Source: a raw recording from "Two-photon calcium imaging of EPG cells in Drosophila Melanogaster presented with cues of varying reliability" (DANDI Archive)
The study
The authors image EPG neurons, the head-direction (compass) cells of the Drosophila central complex, in head-fixed flies walking on an air-supported ball with visual and/or wind cues. They ask how cue reliability shapes the head-direction signal, and how cues are combined and learned.

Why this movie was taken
It is one of many recordings, not chosen for what it shows. A bright stripe rotates around an adult female (fly 65, 60D05/GCaMP7f) in open loop, independent of her turns; its speed, direction and position are not in the file. GCaMP7f brightens with calcium, a proxy for activity. The protocerebral bridge runs across the frame; each half maps the full circle of directions. Top: fluorescence, mean of 12 planes, so depth is lost. Bottom: same view, rise above each pixel's 20th percentile in this clip, more smoothed; leftover brain movement also shows there. It runs 0 to 29.88 s, 138 frames about 0.22 s apart, each averaging 2 volumes; motion-corrected in plane, enlarged 2x, rotated, possibly mirrored. Scale not recorded. Ball heading, listed each second to 27 s, changes throughout, between 0 and 263 degrees cumulative.

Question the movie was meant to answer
Where in the bridge is EPG activity, and does it change over time while the stripe rotates independently of the fly?

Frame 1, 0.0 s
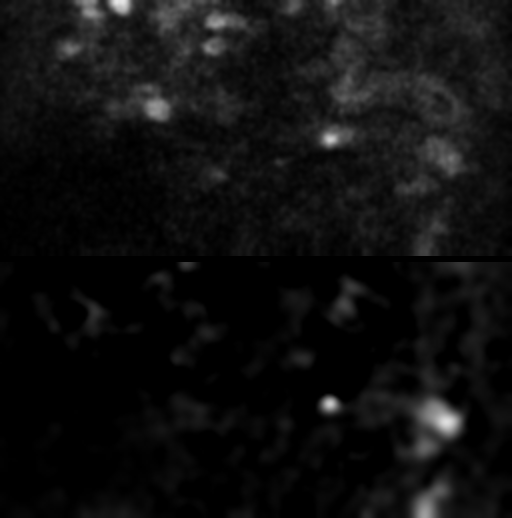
EPG neurons are the fly's compass cells. From other work, each has its dendrites in one wedge of the ellipsoid body and sends an axon to one glomerulus of the protocerebral bridge (PMC5440168). Local excitation and broad inhibition let one group of neighbouring cells win, forming a "bump" of activity. Because each half of the bridge repeats the full circle, one heading should light up one place in each half. Turning signals push the bump around, while visual input, through plastic inhibitory synapses from ring neurons, anchors it to landmarks (PMC12724720). Here the stripe rotates independently of the fly's turns, setting self-motion against vision: the bump may follow either, compromise or wander.

At the start, no EPG bump can be read yet. The bridge shows an apparent rise in the lateral part of one half, another further out at the frame edge, and a small compact spot nearer the middle, but the same three patches open two other recordings of this fly. They therefore look like a start-of-scan transient, with the planes briefly at a different depth, rather than calcium. The opposite half shows only faint rises. The rounded spots above the bridge are probably EPG cell bodies, bright at rest but barely above baseline. One frame cannot show which cue is in control.

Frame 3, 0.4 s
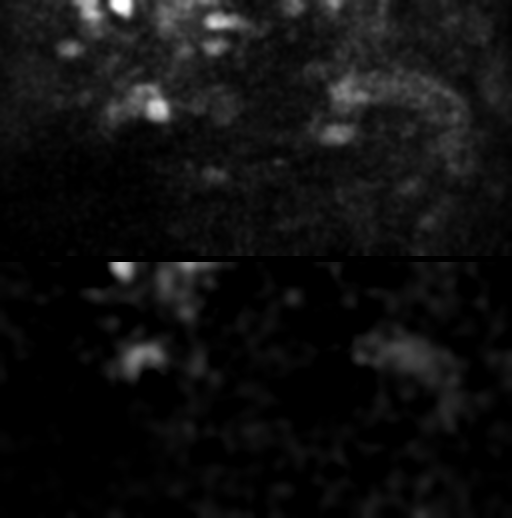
EPG activity now looks more like the paired pattern expected of a compass bump: GCaMP7f is modestly raised along the medial-to-middle stretch of the arching bridge half, and more compactly in the opposite half. Both rises were present about 0.2 s earlier and have strengthened slightly, so they are more credible than a single-frame flash, though whether they sit in matching glomeruli is unclear. The compact one curves around a bright resting spot, so a small tissue shift could contribute. A few probable cell bodies above that half have also brightened.

The opening lateral patches and compact spot vanished together within one frame while the whole bridge changed appearance. GCaMP7f signals usually decay more slowly than that, and a travelling bump would have passed through neighbouring glomeruli. This fits a transient at the start of scanning rather than activity, so it is not evidence that the bump jumped. It is too early to say whether stripe or turning drives it.

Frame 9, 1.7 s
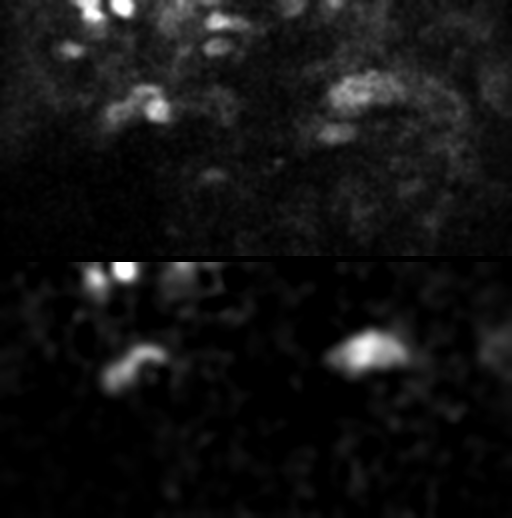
EPG activity has settled into a clear bump. In the arching bridge half, the weak, broad calcium rise drew in toward the medial end within about 0.3 s, then narrowed and strengthened over the next second as the lateral arch dimmed. Neighbouring EPG cells exciting one another while broad inhibition quiets the rest could produce this, though a stronger drive alone could also raise the peak.

The opposite half now holds a longer active strip reaching away from the midline, and its brief medial tail has faded. Activity thus moved the same way across the frame in both halves, toward the midline in one and away from it in the other, as expected if each half repeats the compass circle in the same order. The neighbouring resting spot stayed put, so tissue shift, raised earlier for this half, is now less likely.

One probable cell body has also brightened, perhaps belonging to a newly recruited EPG neuron. Whether turning or the stripe moved the bump remains open.

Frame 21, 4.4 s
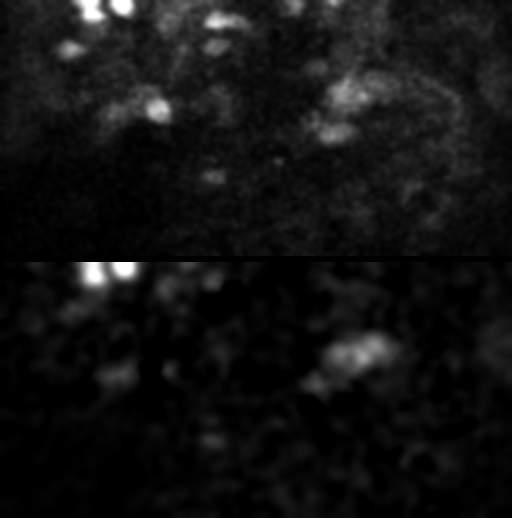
The compass bump mostly held its place for about two seconds, then weakened. From 1.7 to 4.1 s the same EPG terminals stayed active in both bridge halves, as expected if local excitation sustains the winning group. The exception was a brief lean near 3.3 s: the arch's active stretch spread laterally while its medial end dimmed and a faint rise appeared on the midline side of the opposite strip. Both changes run the same way across the frame, as a short excursion of both bump copies would, and they reversed within about half a second. The ball heading is listed as changing throughout and the stripe rotates, so neither dragged the bump away for long.

By 4.4 s GCaMP7f had dropped in both halves. The arching half now extends faintly toward the midline, while the opposite half keeps only its lateral end. That fits another small step in the direction seen by 1.7 s. Resting spots did not visibly shift in plane at this moment, so movement is unlikely to explain most of the drop, though a small change in depth cannot be excluded.

One probable cell body beside its brighter neighbour brightened by 2.6 s and stayed high, perhaps reflecting sustained firing.

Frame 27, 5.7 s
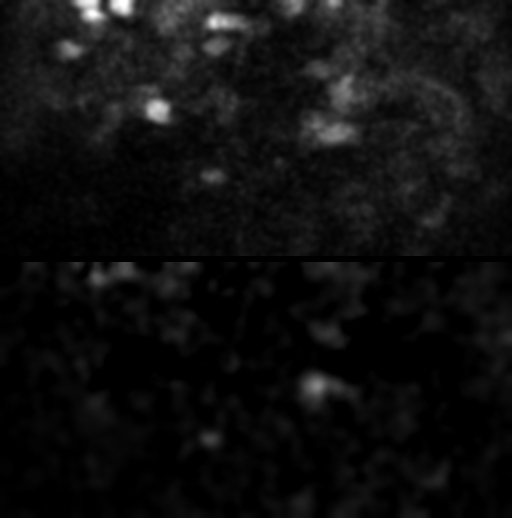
The compass bump is moving along the bridge again and weakening as it goes. In the arching half, EPG terminals on the medial part of the arch lost most of their calcium between 4.4 and 5.0 s, and by 5.2 s the peak lay at the end nearest the midline, where it stayed. This gradual handover, with neighbouring resting spots in place, supports the earlier small step as real bump movement rather than tissue shift. Turning input could be passing activity to adjacent EPG cells, or the rotating stripe could be pulling it; the frames cannot separate these.

The opposite half's strip faded to background, and no clear partner further lateral replaced it, so the matching bump may be too dim or poorly captured.

Two probable cell bodies above that half dimmed together, smoothly over the same 1.3 s. They probably belong to EPG neurons that the bump has left, their calcium clearing as firing falls.

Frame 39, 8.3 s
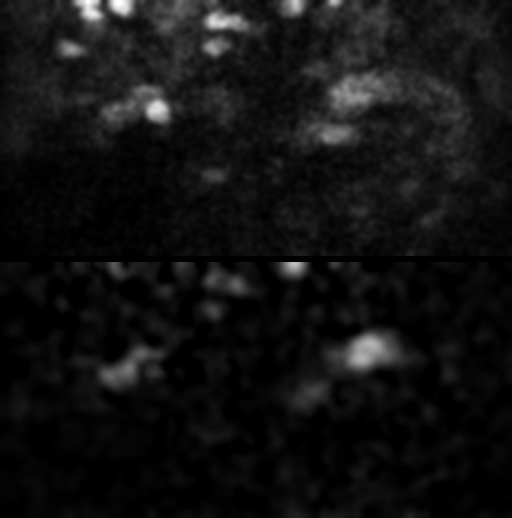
The compass bump has turned back. Until about 7.4 s the EPG terminals nearest the midline in the arching half held their calcium, while the active stretch crept slightly further toward the midline, so the bump was probably still drifting rather than fixed. Their signal then fell by 7.9 s as a faint rise appeared on the neighbouring medial arch, and by 8.3 s the medial-to-middle arch was the strongest site, leaving a weak remnant behind that is probably calcium still clearing. After more than two seconds at the midline, activity thus shifted in under a second, opposite to the last step. A fast handover between neighbours, or a short jump to a newly favoured heading, would both fit.

The opposite half's strip returned at the same time beside its unmoved resting spot, so paired EPG populations were re-recruited together and tissue shift is unlikely. Its absence in between therefore looks more like a poorly captured partner than a lost bump.

A probable cell body at the frame edge brightened late in the midline hold, by 7.4 s, and is still high. It may belong to the midline heading group, with slower somatic calcium. A reversed turn or a pull from the stripe could each have driven the return.

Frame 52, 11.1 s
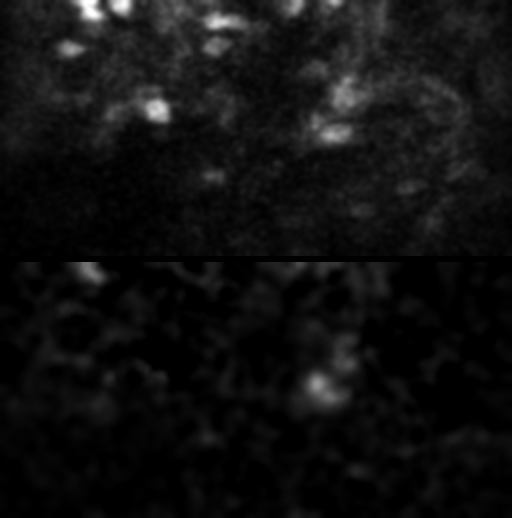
The compass bump held for about two seconds, then stepped back to the end of the arching half nearest the midline. From 8.3 to 10.3 s EPG terminals on the medial-to-middle arch stayed active, strongest near 10 s, and the opposite half's strip persisted with them, as expected of a self-sustaining bump. Calcium on the arch then fell sharply by 10.7 s, drawing in to its medial end as the terminals nearer the midline rose, and these led by 11.1 s with a weak remnant left behind. The active stretch shrinking toward its new site suggests a handover between neighbours, though clearing calcium would blur a jump.

The opposite strip faded by 10.7 s, just as it did on the previous visit to this site. This repetition strengthens the idea that this heading's partner is poorly captured; only a doubtful rise lies further lateral. Part of the new signal overlaps a resting spot, so slight tissue movement may shape it.

The bump has now gone to the midline, back and to the midline again. A turning fly could produce such reversals, and a rotating stripe could too if it carries the bump back once per turn, so the cue is still open.

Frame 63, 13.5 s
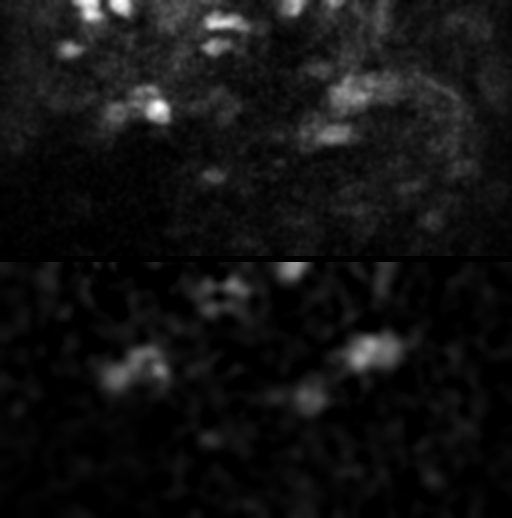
The compass bump held at the midline end of the arching half for about 1.5 s, then returned to the arch in under a second. EPG terminals near the midline stayed active to 12.6 s while the arch fell quiet, and their active stretch again crept slightly further toward the midline. A faint rise appeared on the arch at 12.6 s, was clear by 12.9 s and had spread slightly laterally by 13.5 s. The old site is fading but still visible, probably calcium clearing after firing fell, though brief co-activity of two EPG groups is possible.

The new peak lies lateral of the stretch that was fading at 11.1 s, with little signal in between. This leans toward a jump between competing groups, but a fast sweep could escape this sampling.

The opposite half's strip reappeared at 12.9 s together with the arch, a second paired return that supports real re-recruitment. Its absence during the hold again fits a poorly captured partner. The probable cell body at the frame edge brightened again from about 12.2 s, before the arch did, and is still high, which strengthens its link to the midline heading. The bump has thus alternated between two favoured regions, but the cue behind each switch remains unresolved.

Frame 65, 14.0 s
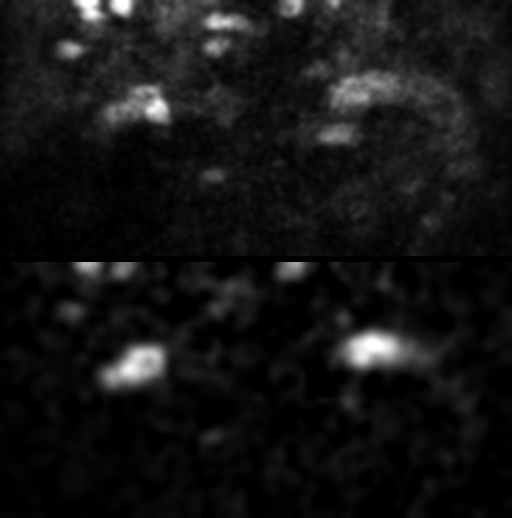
The compass bump has consolidated at its new heading: EPG terminals on the medial-to-middle arch and in the opposite half's strip strengthened together over about half a second. Meanwhile, the old site near the midline lost its remaining calcium rise by 13.7 s. This favours a fading trace over the sustained co-activity of two groups considered earlier, and fits one group winning while broad inhibition silences its rival, though inhibition is not seen directly.

By 14.0 s a weak tail reaches laterally along the arch, while the opposite strip's strongest signal has filled in closer to the midline. These small changes run the same way across the frame, as a slight advance of both bump copies would, but the arch peak itself barely moved, so stronger recruitment of neighbours is equally possible.

Several resting spots, probably cell bodies, also rose, and the one beside the strip changed shape, so slight brain movement may exaggerate the gain there. Whether turning or the stripe supplied the extra drive remains unknown.

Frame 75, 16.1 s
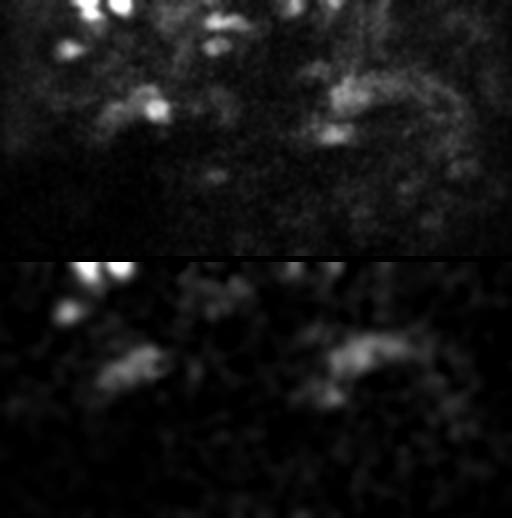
The compass bump peaked, held for about a second and has now weakened sharply in both bridge halves. EPG terminals on the medial-to-middle arch and in the opposite strip strengthened together until about 14.4 to 14.6 s, then eased but kept their positions to 15.7 s. A faint tail reached down the lateral arch meanwhile, probably weak recruitment of neighbouring EPG cells. Because the peak did not follow it, the slight advance suggested earlier did not become a real shift.

Between 15.7 and 16.1 s, calcium fell in both copies and the tail vanished. What remains on the arch leans medially, and a small rise has appeared at the midline end, overlapping a resting spot. With the opposite strip fading too, this resembles the start of another return to the midline site, though tissue movement could add to the small rise.

Three probable cell bodies above the opposite half brightened and stayed high as the terminals dimmed. Calcium probably clears more slowly in somata, or these cells represent another heading.

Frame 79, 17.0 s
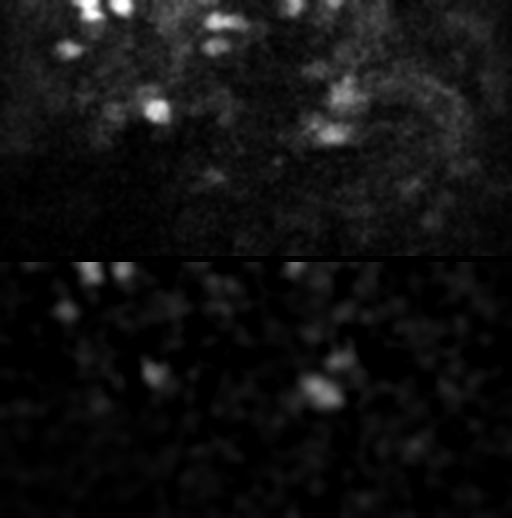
The compass bump has moved back to the midline end of the arching half, its third visit, this time as a graded handover. From 16.1 to 16.4 s calcium fell along the middle of the arch while EPG terminals at its medial end brightened and those at the midline site rose. By 16.8 s these two neighbouring groups were about equal, and by 17.0 s the midline site led with a weak remnant behind. An intermediate group gaining calcium before losing it argues for a sweep through adjacent EPG cells here, rather than a jump, though turning and stripe input could each push it.

The opposite strip faded once more, with no clear partner elsewhere. The compact rise left there at 17.0 s sits on the resting spot, so it is probably slight tissue movement.

The three probable cell bodies above that half dimmed mostly after 16.6 s, behind the terminals. This favours slower somatic calcium clearance over the earlier idea that they represent another heading.

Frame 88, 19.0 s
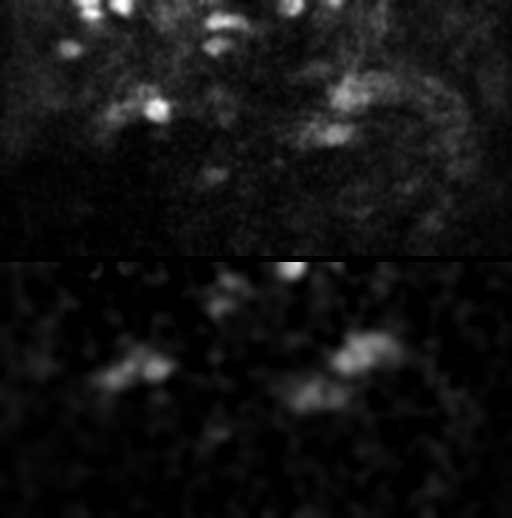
The compass bump held at the midline end of the arching half for over a second, then switched back to the arch. EPG terminals near the midline stayed active to 18.5 s while the rest of the bridge was almost quiet, and their active stretch crept further toward the midline. By 18.8 s calcium had risen on the medial-to-middle arch while the midline site was still strong. By 19.0 s the arch led, having filled in toward its medial end, and the old site was fading.

The arch thus lit up beyond its medial end first, unlike the graded sweep at 16.4 s. As at 12.9 s, this leans toward a distant EPG group taking over, though a sweep lasting a few tenths of a second could be missed and clearing calcium exaggerates the overlap.

The opposite strip returned together with the arch, extending well beyond its resting spot, a third return matching this pairing. The probable cell body at the frame edge brightened from 18.3 s, before the arch and late in the midline hold, for the third time. It therefore probably belongs to the midline heading group rather than to the newly recruited neurons. The cue behind the switch remains unknown.

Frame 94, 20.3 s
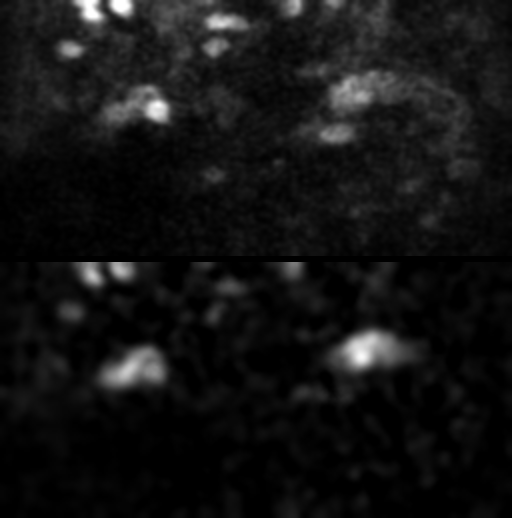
The compass bump has consolidated on the arch, but the rival group gave way slowly this time. From 19.0 to 19.8 s, EPG terminals near the midline kept a weak calcium rise alongside the arch. It was nearly gone by 20.1 s, as the opposite strip strengthened, and the arch clearly gained by 20.3 s. This lingering for about 0.8 s, longer than after the 12.9 s switch, could be calcium clearing after stronger firing, or low-level firing until the arch group won and broad inhibition silenced it.

By 20.3 s the arch has a faint lateral tail but its peak has not moved outward, so this looks like stronger drive at the same heading.

Three probable cell bodies above the opposite half brightened from about 19.4 s, two of them first. Their second rise with the arch state supports membership of that heading group. The frame-edge cell body stayed bright through 20.1 s and then dimmed, about as long after the midline terminals as slow somatic calcium would allow.

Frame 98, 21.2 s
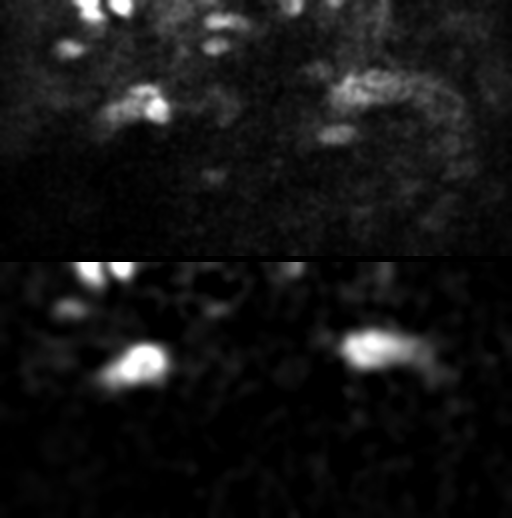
The compass bump held at its arch heading for about half a second, then strengthened abruptly and crept along the bridge. EPG terminals in both halves changed little to 20.7 s, gained calcium by 20.9 s and were much brighter by 21.2 s. The medial edge of the arch's active stretch has meanwhile drawn in, and a tail reaches down its lateral side. The opposite strip's strongest signal, further from the midline at 20.5 s, now lies at its medial end.

These shifts run the same way across the frame, with nearby resting spots largely in place. That supports a small real advance of both bump copies better than at 14.0 s, when the arch peak barely moved. EPG cells on the leading side are probably being recruited as those behind fall quiet; a turning signal or the stripe could supply the extra drive.

The three probable cell bodies above the opposite half rose with the terminals, mostly after 20.5 s, further linking them to this heading group.

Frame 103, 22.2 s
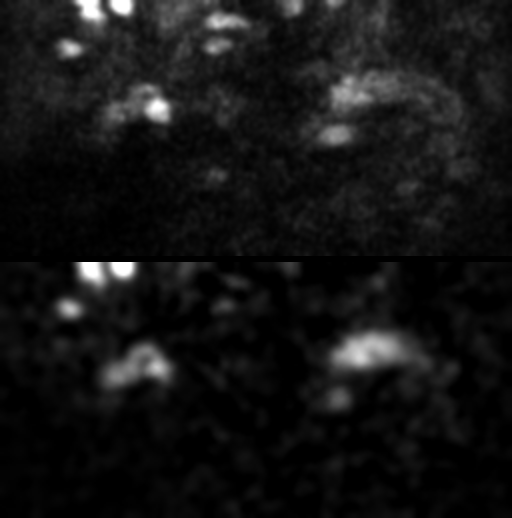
The compass bump peaked and is now weakening in both bridge halves, much as it did before its previous departure from the arch. EPG terminals on the arch and in the opposite strip stayed strong to about 21.6 s, when a tail reached furthest down the lateral arch. The peak did not follow, and over the next 0.6 s calcium fell in both copies as the arch's active stretch spread back toward its medial end. The small advance I favoured at 21.2 s was therefore brief, perhaps only wider recruitment during a surge of drive.

The resting spot just beneath the arch's medial end also rose, but it began as a slanted streak and had eased by 22.2 s, so slight tissue movement is as likely as renewed activity at the midline site.

The three probable cell bodies above the opposite half stayed bright as the terminals dimmed, again consistent with slower somatic calcium clearance. Neither turning nor the stripe can be singled out as the cause of the fading.

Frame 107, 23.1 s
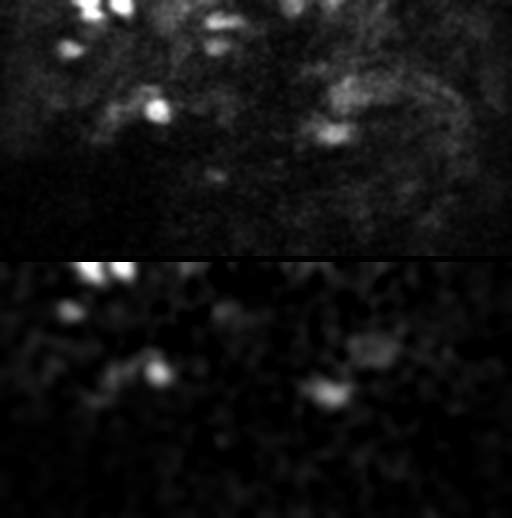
The compass bump has returned to the midline end of the arching half, its fourth visit. The fading I described at 22.2 s was interrupted: both bump copies briefly strengthened at 22.5 s, with a short lateral extension of the arch. Calcium then fell sharply in both halves while EPG terminals at the midline site rose from 22.7 s, led by 22.9 s and held to 23.1 s. The rise spreads beyond the resting spot toward the midline, making real recruitment more likely than tissue movement alone.

The arch leaned medially at 22.7 s, but its medial end never brightened, and the last remnant lies mid-arch. This is less clearly a sweep than the third visit, and a competitive takeover fits as well.

The opposite strip is thin and faint, reaching slightly further from the midline, perhaps a weak trace of the missing partner. The resting spot beside it stayed raised as the strip fell, brightening in place rather than shifting sideways, so it may be an EPG structure with slow calcium or may reflect a slow change in depth. The three probable cell bodies are still bright, with only the lowest clearly dimmer, so somatic calcium again outlasts the terminals.

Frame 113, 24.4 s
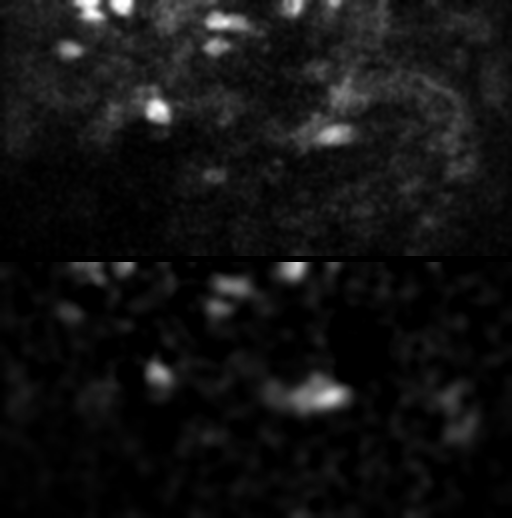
The compass bump is holding at the midline end of the arching half and spreading further toward the midline. The medial arch kept a faint link to this site until 23.6 s, then went quiet, so the handover was more sweep-like than I judged at 23.1 s. From 24.0 s the active stretch lengthened well beyond the resting spot, probably as adjacent EPG terminals were recruited. The same inward creep marked the three earlier visits.

From 24.2 s GCaMP7f also rose weakly at the far lateral end of the same half, and more clearly by 24.4 s. Because each half maps a full circle, its two ends represent neighbouring headings, so this could be the bump beginning to wrap around. A similar weak rise appeared there at 18.5 s, also late in a midline visit, which makes chance or movement less likely, though the signal is small. The opposite strip faded without a clear new partner.

The three probable cell bodies finally dimmed, while two nearer the midline and one at the frame edge brightened, mostly from 24.2 s. For the frame-edge cell this is the fourth rise late in a midline visit, so it probably belongs to the midline heading group, with somatic calcium lagging the terminals; the other two are less certain.

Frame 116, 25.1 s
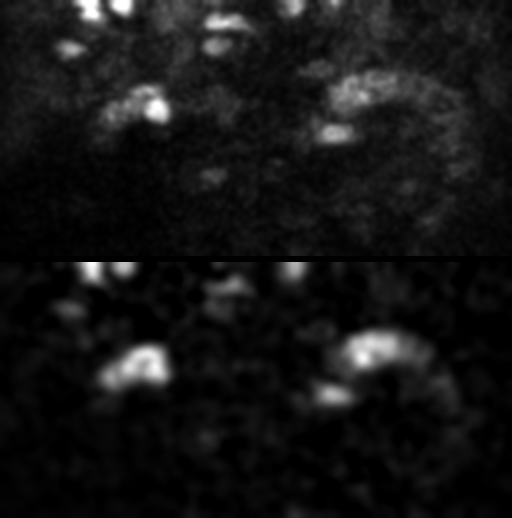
The compass bump has switched back to the arch after about two seconds at the midline end. The far side of the midline group lost calcium first, between 24.4 and 24.6 s. At 24.9 s EPG terminals on the medial-to-middle arch and in the opposite strip rose together, and by 25.1 s both were strong, with a faint tail down the lateral arch. This fourth paired return again supports real re-recruitment of one heading group.

The early retreat of the far side would suit a sweep back toward the arch, but the arch rose beyond its medial end while the midline site was still active, so a competitive takeover fits too. The compact remnant there overlaps the resting spot, so it is not clean evidence of continued firing.

The far-lateral rise eased from 24.6 s and no signal travelled up the lateral arch ahead of the switch. The wrap-around raised at 24.4 s therefore went no further that the frames can show, although a very fast pass would be missed.

Two of the three probable cell bodies above the opposite half brightened by 25.1 s, while the frame-edge cell and, less clearly, the pair nearer the midline began to dim, which supports their belonging to different heading groups.

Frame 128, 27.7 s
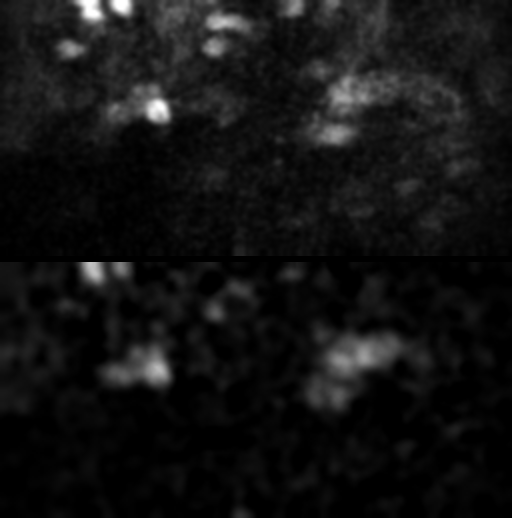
The compass bump held on the arch for about two seconds, then weakened in both bridge halves and began to lean back toward the midline. EPG terminals on the medial-to-middle arch and in the opposite strip stayed active together to 27.3 s. At 26.6 to 27.0 s a tail ran down the lateral arch to its far end while a faint rise appeared on the midline side of the opposite strip. Both extend the same way across the frame, as brief recruitment of neighbours in both copies would, but the peak moved out only slightly and returned.

The midline site rose again from 27.3 s. By 27.7 s calcium had dropped in both copies, and the arch's activity spread medially to meet it. This resembles the start of the graded third handover, but the midline site does not yet lead.

That site's earlier remnant lasted beyond 26 s, rather long for calcium clearance alone, but it had shrunk to the resting spot by 26.6 s. Weak continued firing is possible, though a change in that spot itself could contribute. The three probable cell bodies have all dimmed since 26.8 s, the lowest most and only one still strongly bright.

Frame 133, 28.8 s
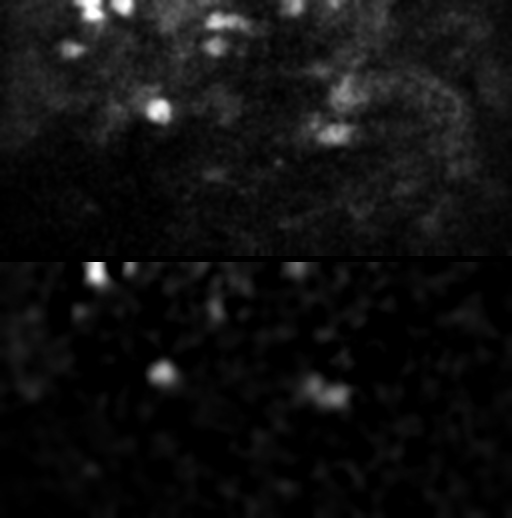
The compass bump has reached the midline end of the arching half for a fifth time, completing the graded handover begun at 27.7 s. EPG activity drew in from mid-arch to its medial end by 27.9 s, faded there by 28.6 s, and left the midline site leading. That site barely strengthened, so the arch group's loss of drive mattered more than a surge in its rival. The opposite strip vanished too, but its resting spot stayed steadily raised without shifting, so it may be an EPG structure with slowly clearing calcium, or a slow change in depth.

Midline visits began near 5, 11, 17, 23 and 28.6 s, a cycle of about 5.9 s. Such regularity suggests a periodic drive, probably the rotating stripe: in another fly of this study under a rotating stripe, the bump also cycled about every 5.8 s. The listed ball heading swings with a similar rhythm here, so rhythmic turning could move the bump too, but the fly may itself be turning with the stripe. One-way circling with part of the path missed is possible, but the visible path is a swing over a few neighbouring glomeruli.

